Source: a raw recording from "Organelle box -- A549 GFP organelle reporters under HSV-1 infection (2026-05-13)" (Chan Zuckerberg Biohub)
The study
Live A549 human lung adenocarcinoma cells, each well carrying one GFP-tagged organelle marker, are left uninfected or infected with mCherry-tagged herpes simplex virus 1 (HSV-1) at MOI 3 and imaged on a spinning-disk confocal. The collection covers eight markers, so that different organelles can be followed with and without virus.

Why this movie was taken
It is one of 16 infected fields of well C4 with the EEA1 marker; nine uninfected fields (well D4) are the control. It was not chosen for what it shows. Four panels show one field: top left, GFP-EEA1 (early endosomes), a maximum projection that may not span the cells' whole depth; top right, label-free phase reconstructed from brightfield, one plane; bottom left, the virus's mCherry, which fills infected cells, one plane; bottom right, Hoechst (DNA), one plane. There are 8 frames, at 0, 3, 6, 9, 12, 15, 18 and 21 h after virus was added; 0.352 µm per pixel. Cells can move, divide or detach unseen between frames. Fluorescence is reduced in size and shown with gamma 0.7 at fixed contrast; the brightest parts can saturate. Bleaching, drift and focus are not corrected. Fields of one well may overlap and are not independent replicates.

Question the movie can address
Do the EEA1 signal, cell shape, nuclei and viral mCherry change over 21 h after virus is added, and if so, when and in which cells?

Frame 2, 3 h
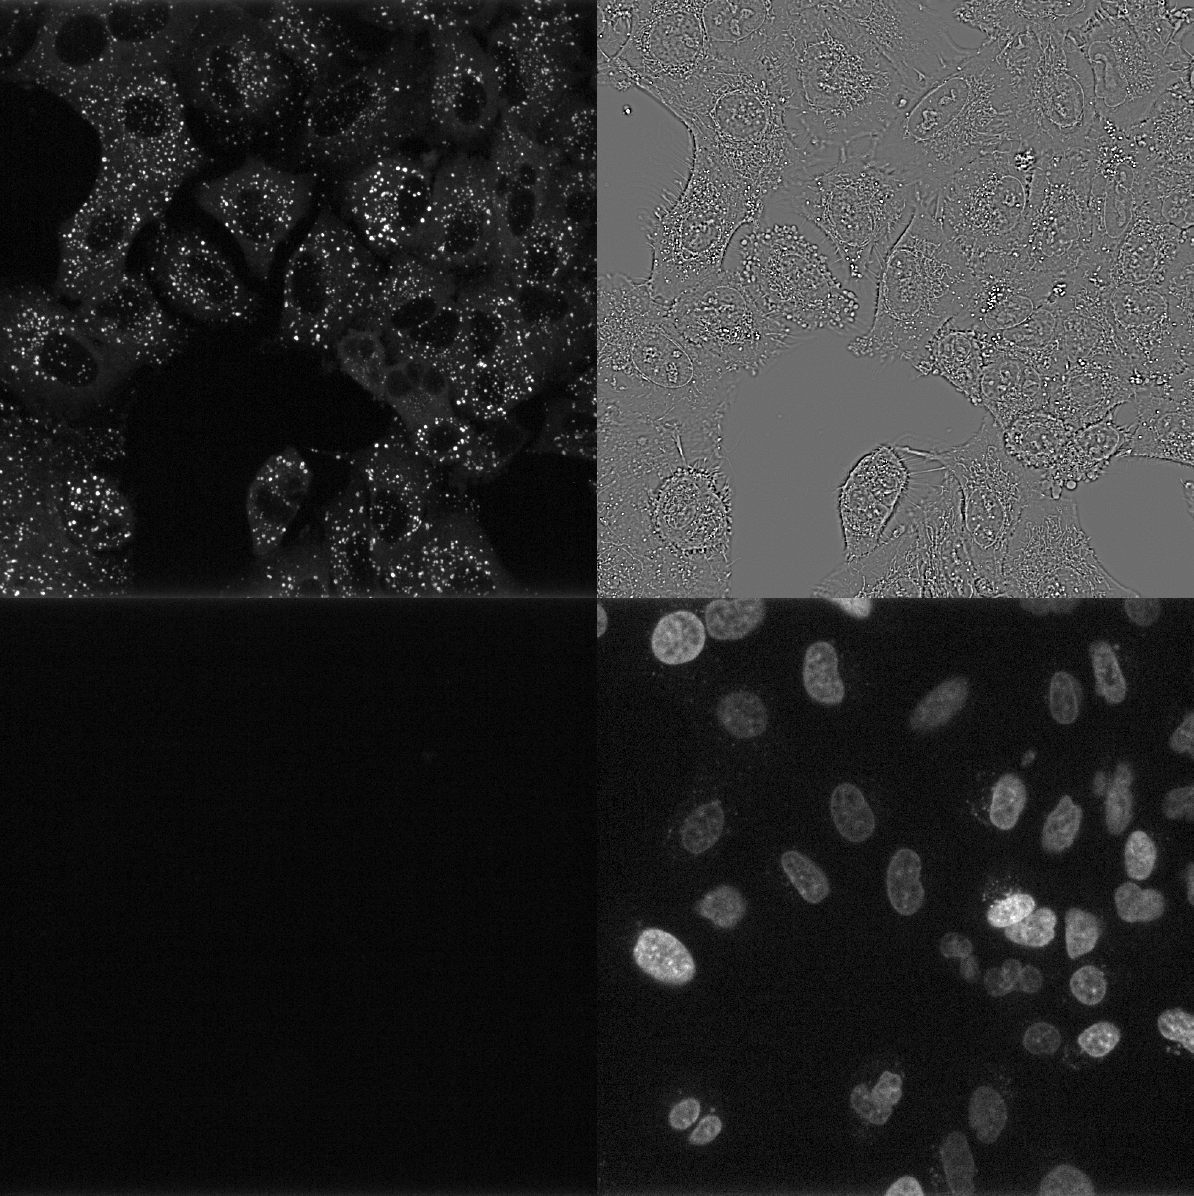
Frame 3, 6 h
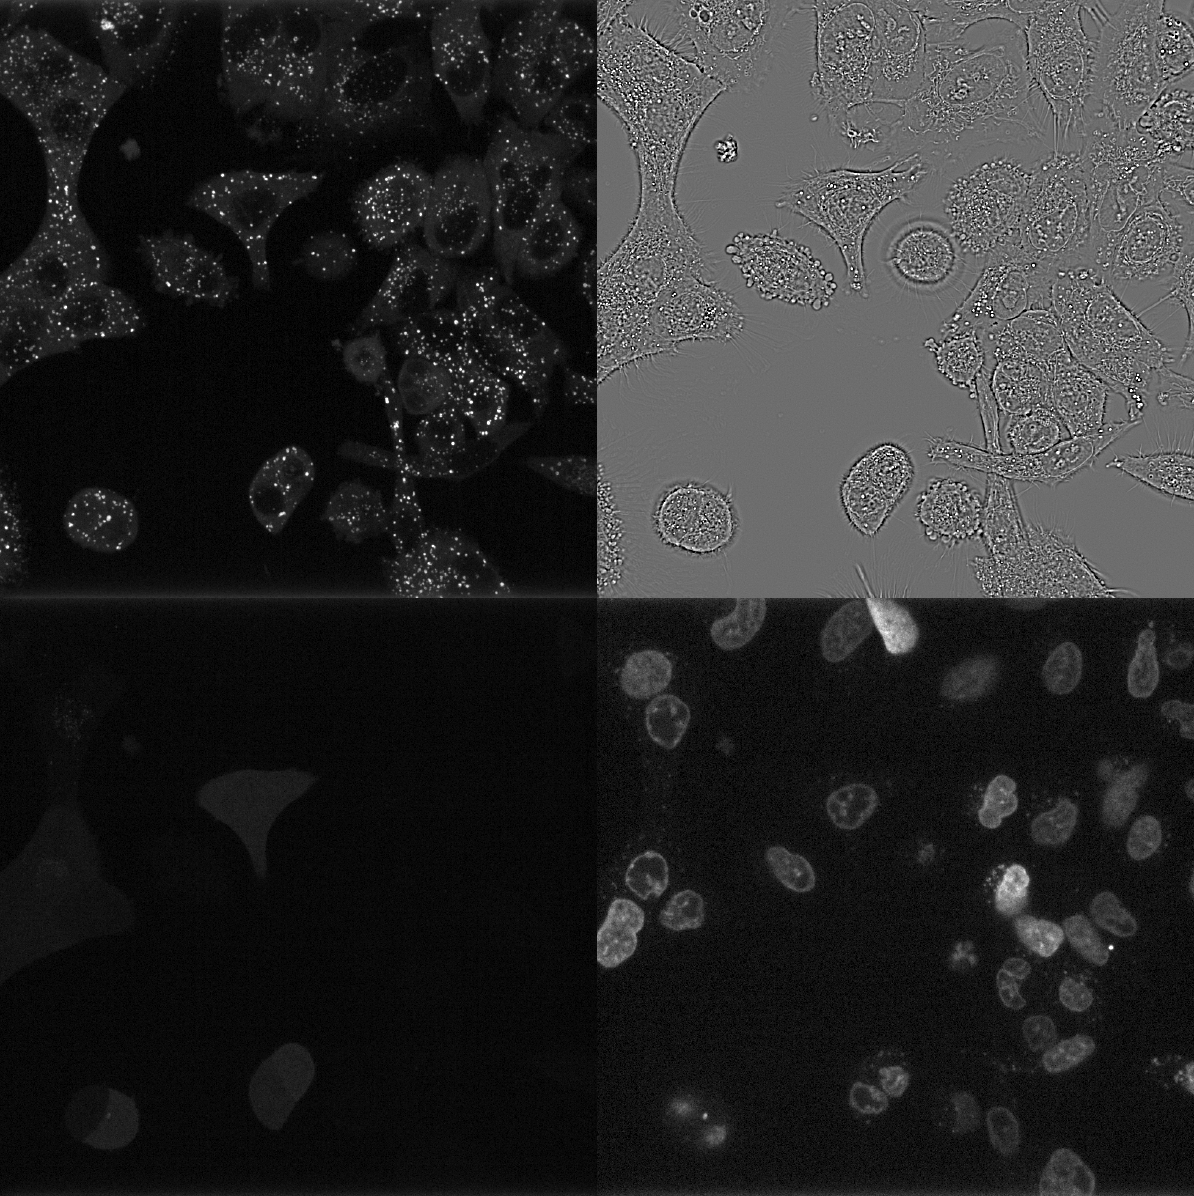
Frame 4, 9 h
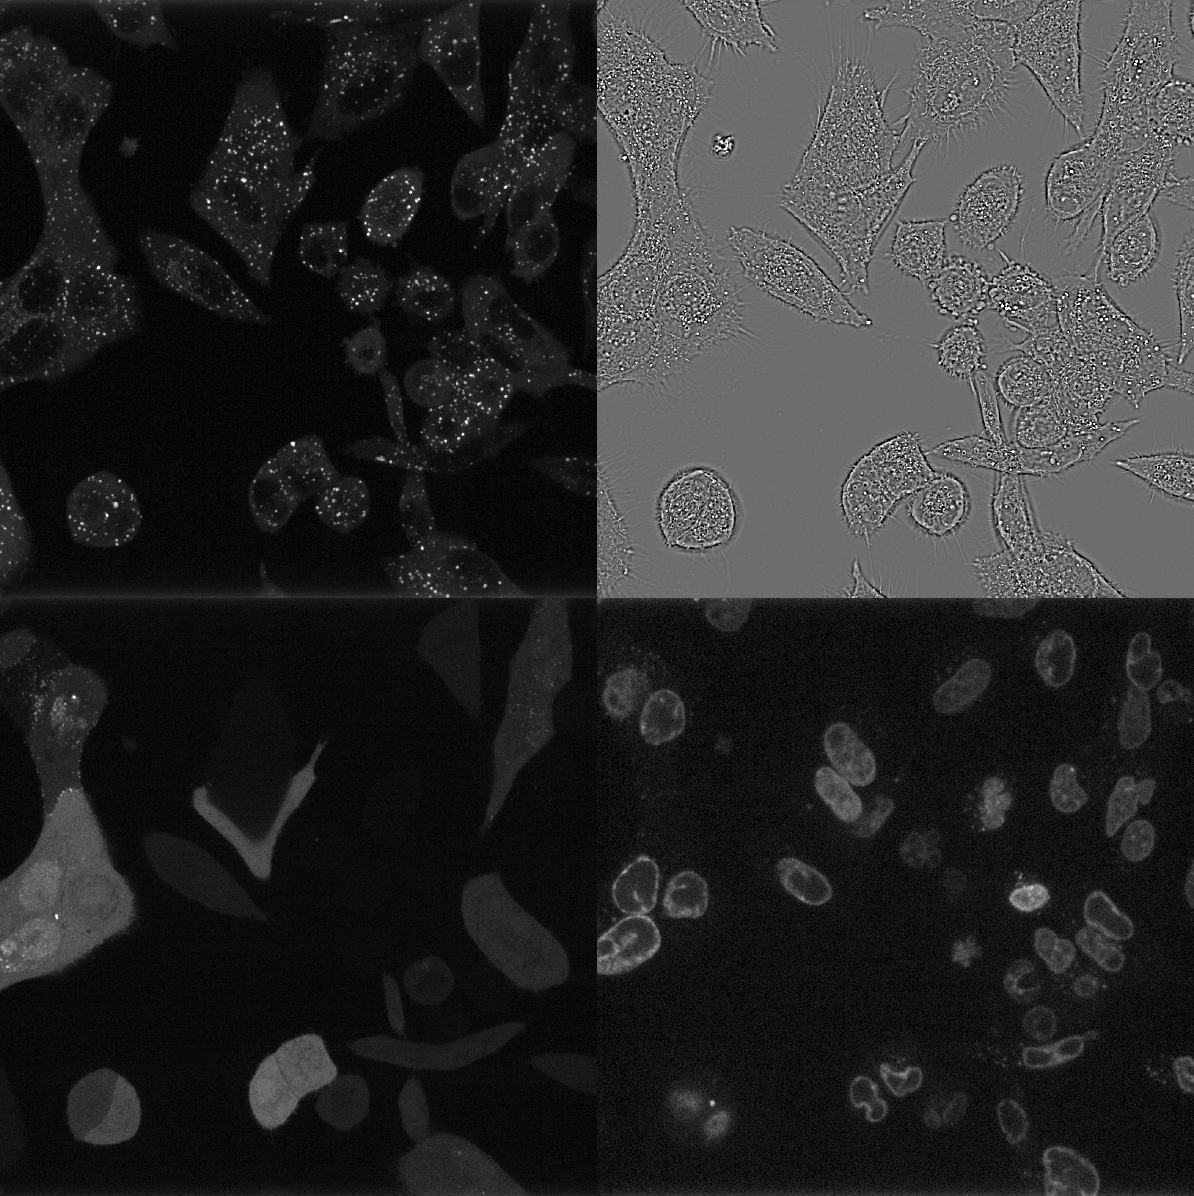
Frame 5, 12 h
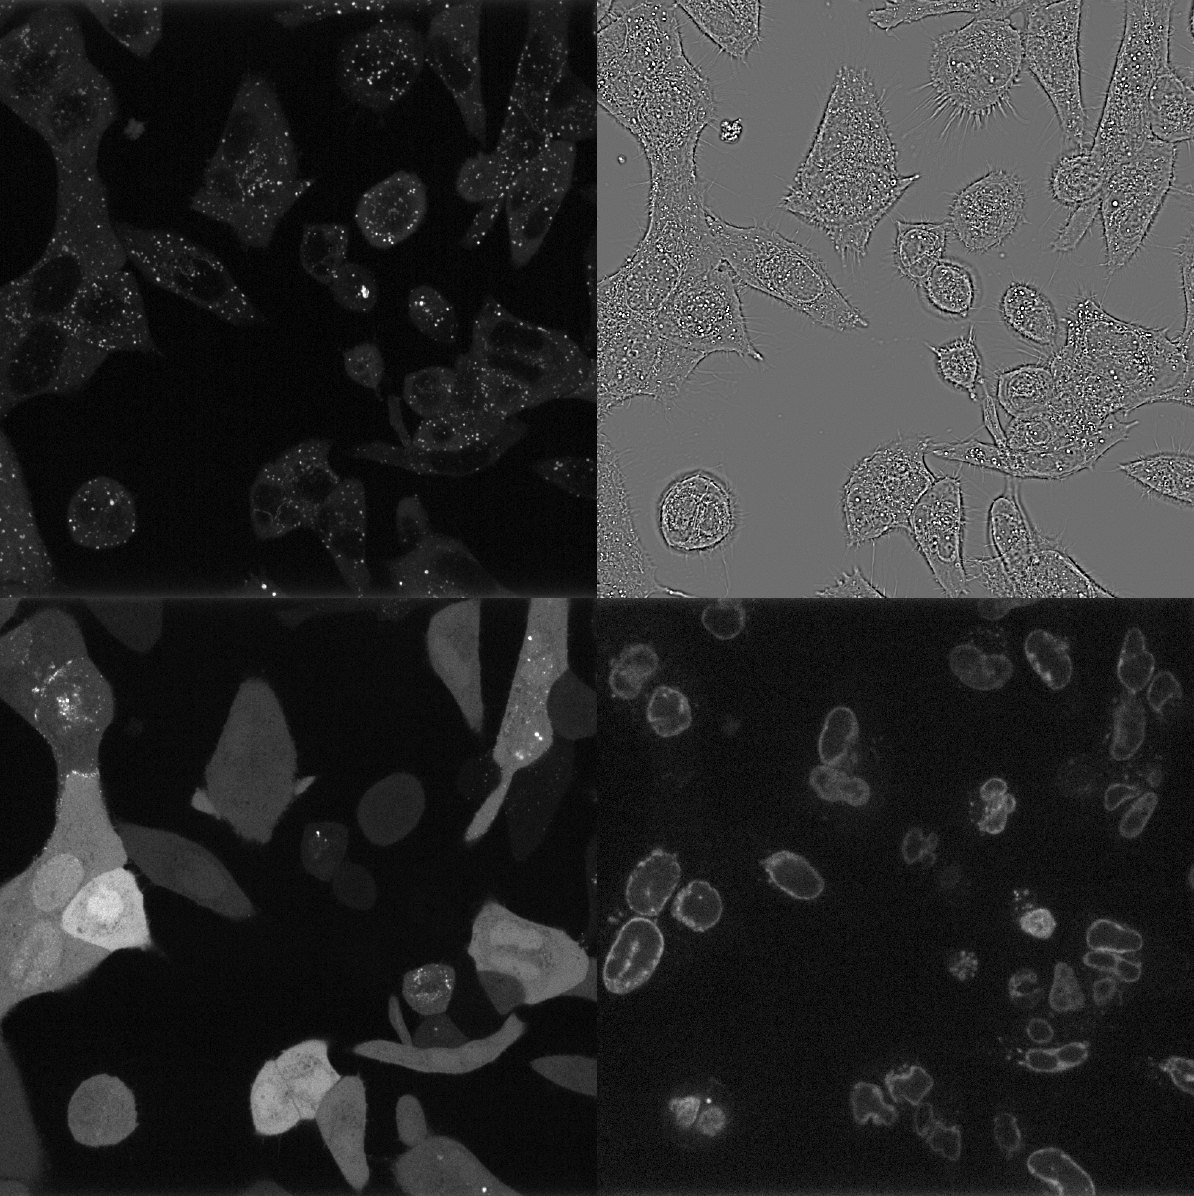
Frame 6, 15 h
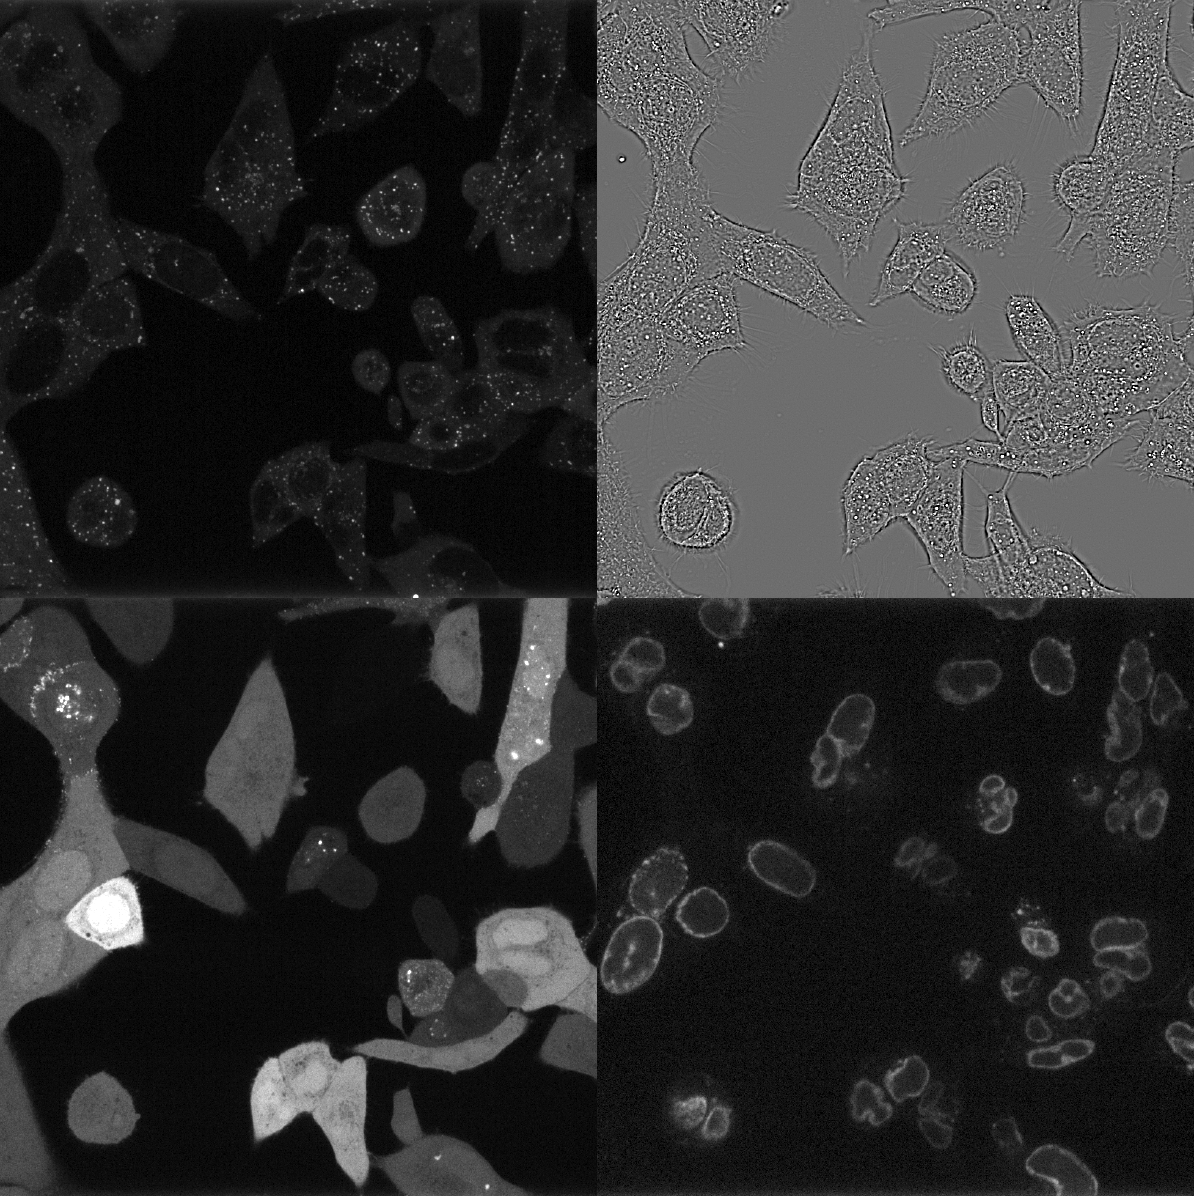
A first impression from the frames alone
Early contraction precedes detectable mCherry and partly reverses while infection advances. Seen: cells pull apart by 3 h, with no mCherry anywhere, and cover falls to about half by 6 h. The beaded cell is then a smooth spread spindle by 9 h and the fringed upper cell re-spreads by 15 h, both as mCherry rises. Per the notes, uninfected fields show no such contraction. Known: HSV-1 cytopathic rounding is usually described as progressive. Inference: there may be an early, transient adhesion or contractility response to entry or immediate-early expression, followed by recovery of adhesion. An inoculum or medium-change effect is not excluded.

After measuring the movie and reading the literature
Infected cells shrink early; a few re-spread
Within six hours of adding herpes virus, lung cells pull in their edges in all four infected fields checked, largely before the virus's red marker is visible across the field, and three hand-picked cells later spread out again in part.

Three limits come first. Only 3 hand-picked cells were outlined over time; no mock-inoculum field exists; and whole-field recovery is weak, 4-23% of the loss by phase and 0-9% by GFP.

The early contraction itself is solid. In all 4 infected fields opened a spread sheet pulls apart, losing 22-43% of its phase cover by 6 h, while 2 of 2 uninfected fields gain cover. In the main field GFP cover goes from 0.79 to 0.52 at 6 h and 0.46 at 12 h. Nuclear counts do not fall, so retraction is likelier than detachment, though the segmentation is noisy. At 3 h the loss is slight: none by phase in two fields, 8% in the other two. All infected fields are from one well.

Contraction outruns the visible reporter at field level: at 6 h, 65-100% of the eventual loss has occurred, with 24-40% of cell area mCherry-positive. Cell by cell the support is thinner. The beaded cell is visibly retracted at 3 h without mCherry, but the large C4_14 cell and the fringed cell contract mainly in the same interval in which mCherry first appears. Field C4_15 already has labelled cells at 3 h. Reporter lag and an undisclosed promoter mean contraction need not precede viral gene expression.

Three of three chosen cells re-spread in part. The large C4_14 cell falls from about 4,860 um2 to 1,620 at 6 h and returns to 3,500 by 21 h, in GFP and phase alike. The beaded cell goes 842, 628, 820 um2 at 3, 6 and 21 h. The fringed cell goes 1155, about 800, about 950 um2 at 9, 12 and 15-21 h. The last two changes could be ordinary shape fluctuation, and how many cells re-spread is unknown.

GFP is a projection that may miss depth, and phase is one plane. Because the two agree, they are unlikely to have produced the contraction or the large cell's re-spreading; the small field-level regain is less safe.

The best reading is an early HSV-1 cytopathic contraction with partial later re-spreading in some cells. Virus as cause is inferred from the uninfected well and later labelling of nearly all cell area. Contractility, adhesion and entry were not tested. Late flattening is a live rival to active recovery.

HSV-1 rounding is well known; a reporter study at MOI 3 places it with gC and continues it later. Contraction followed by re-spreading is published for vaccinia. HSV pUL7-pUL51 stabilises focal adhesions, a candidate only. What may be new is this order in HSV-1-infected A549 cells; my search for it was limited.

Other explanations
1) Inoculum or medium-change shock, sole cause about 0.1: the one late cell and spreading controls argue against it, but no mock treatment is documented. 2) Well or plating effect about 0.05: one well per condition; 0 h phase cover 0.63-0.81 against 0.77-0.82. 3) Incoming cells taken for re-spread ones, about 0.05 for the beaded and large cells, which stay in place with continuous GFP; 3 h gaps leave doubt. 4) Late flattening or loss of cortical tension, about 0.4 for the re-spreading part: not separable. 5) Ordinary shape fluctuation, about 0.3 for the beaded and fringed cells (changes of about 20-30%, and the beaded cell itself varies 812-736-820); unlikely for the large C4_14 cell (threefold fall, then twofold rise). 6) Projection, focus or display: the GFP projection may miss depth and thin edges, and phase is one plane. Both give the contraction, and for the large cell thresholds 10, 12, 15 agree, so they are unlikely to create either; the modest field-level regain seen by phase but hardly by GFP could be partly such an effect.

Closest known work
Nearest for HSV-1: PMC7948757 (opened at passages), a live eYFP-ICP0/gC-mCherry reporter, mostly MOI 3. Cells start to round in stage 3 when gC appears and are rounded with blebs in stage 4. Same: live HSV-1 rounding. Differs: rounding placed later and persisting; no re-spreading in the passages read.
Nearest for the sequence: PMC5425256 (opened at passages), vaccinia F11/RhoC-ROCK contraction and blebbing, maximal about 3 h 40 min, then re-spreading. Same order; different virus, mechanism not tested here.
PMC6249643 (opened at passages): label-free; HSV-1 CPE from 8-10 h in HeLa with samples at 0 and 8-16 h, so an early phase would be missed; volume oscillates with VACV, not HSV.
PMC5215335 (opened at passages): HSV-1 pUL7-pUL51 stabilises focal adhesions; mutants round faster; fixed cells, no transient contraction in passages read.
PMC2882321 and PMC10385634: search results only, not opened.
Left as possibly new: the contract-then-partly-re-spread order in HSV-1-infected A549 cells, shown here in three chosen cells.

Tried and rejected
GFP dimming as the cause of lost cover: rejected, phase texture falls too; GFP-or-mCherry union also falls and shows only about 0-14% regain. Detachment as main cause: nuclear counts do not fall, noisy. Focus or threshold artefact for the large C4_14 cell: three thresholds and the phase edge agree. Fringed-cell 12 h outline first included a neighbour; corrected. Strong field-wide recovery: rejected. 3 h mCherry from an absolute cut was partly uneven background; a local z-score leaves C4_15 as positive, and a borderline spot in C4_2 (z 8.4) that is floating debris. Withdrawn from the first version: a fold-change of mCherry, since display is gamma-coded, and 'smaller cells often stay contracted', which I did not count. Not done: 12 other infected and 7 other uninfected fields, and blind tracking of all cells.

